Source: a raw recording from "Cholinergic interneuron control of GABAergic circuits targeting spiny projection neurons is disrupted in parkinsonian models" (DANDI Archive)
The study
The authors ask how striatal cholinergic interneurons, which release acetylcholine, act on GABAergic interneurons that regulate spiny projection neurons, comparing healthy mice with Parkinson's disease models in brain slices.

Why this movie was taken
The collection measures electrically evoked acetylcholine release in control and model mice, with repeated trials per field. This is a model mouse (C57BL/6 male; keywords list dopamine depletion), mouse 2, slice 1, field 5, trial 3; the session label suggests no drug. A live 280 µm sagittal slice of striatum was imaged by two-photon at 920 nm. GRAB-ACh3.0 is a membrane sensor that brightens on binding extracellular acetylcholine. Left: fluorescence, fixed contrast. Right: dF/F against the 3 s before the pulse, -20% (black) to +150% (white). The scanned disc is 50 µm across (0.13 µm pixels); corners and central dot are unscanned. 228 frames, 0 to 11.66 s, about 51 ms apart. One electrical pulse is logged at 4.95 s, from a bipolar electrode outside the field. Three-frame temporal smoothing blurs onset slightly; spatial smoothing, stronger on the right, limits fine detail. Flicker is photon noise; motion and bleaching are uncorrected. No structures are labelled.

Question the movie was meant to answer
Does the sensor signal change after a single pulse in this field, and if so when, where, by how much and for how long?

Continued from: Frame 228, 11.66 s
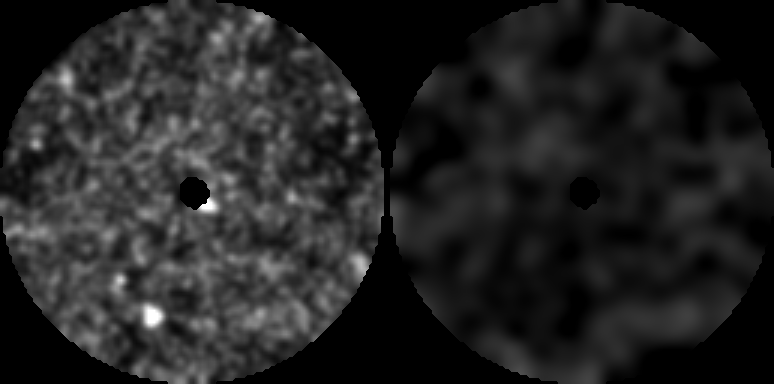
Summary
Striatal cholinergic interneurons supply this neuropil with densely branched axons, so acetylcholine released from many varicosities has only micrometres to travel, and cholinesterase and diffusion clear it quickly. GRAB-ACh3.0 on cell membranes reports what is bound. From 0 to 4.83 s the tissue rested: the sensor dimmed field-wide by about 8%, most of it in the first 1.5 s, as bleaching would, and flickered without any lasting local event. The evoked rise begins in the frame labelled 4.93 s, whose scan spans the logged pulse at 4.95 s; smoothing spreads a trace into 4.88 s. Neuropil near the centre appears to lead, but other fields show the same order, which fits scan timing rather than a wave. The signal averaged about +52% at 5.03 s, as expected if the pulse fired many cholinergic axons nearly together. Recovery was equally widespread, passing half of peak near 5.30 s, +14% at 5.44 s and +2% by 5.96 s. From then to 11.66 s the neuropil stayed at rest, with no visible second release.

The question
Yes: one pulse raised the sensor signal, and this trial shows that clearly. The rise starts within about one frame of the pulse, peaks near +52% (field average) at 5.03-5.09 s, halves by about 0.35 s after the pulse and is essentially gone by 1 s (5.96 s). It covers most of the field. The strongest patch reaches about +100%; the response is weakest in the poorly labelled area and around compact bright spots. Where is answered only partly: the uneven pattern is real, but smoothing and noise prevent assigning release to single varicosities. Two control fields peaked near +16% and +96%, and four model fields including this one between +52% and +120%, so this trial cannot show whether the disease model changes release.

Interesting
1. The response is patchy in a lasting way: maps at the peak and up to about 0.5 s after the pulse share the same strong and weak places, unlike resting flicker. Weak places include bright compact spots that rise only about 10-15% and dark profiles, some rimmed by membrane, so sensor content explains part of it; clustered release sites may explain the rest. High confidence for the pattern, low for its cause; test by averaging trials and adding a structural label.

2. The decay looks like a single phase with a time constant near 0.3 s and no resolved tail. It halves later (0.35 s after the pulse) than in five other fields (0.24-0.29 s), so the sensor can dim faster and may not be the only brake here. Slower clearance or slightly prolonged release is possible, as are differences between slices. In other striatal slices, blocking cholinesterase lengthens this signal (PMC13449880). Moderate confidence for the shape, low for its cause; test with repeated trials and graded cholinesterase inhibition.

3. The late signal sits about 4% below its reference level, but it follows the slow decline already present before the pulse, so bleaching explains it and no drop in tonic release is needed. Moderate confidence; compare with unstimulated trials. Muscarinic autoreceptor after-effects on release would need a second pulse.

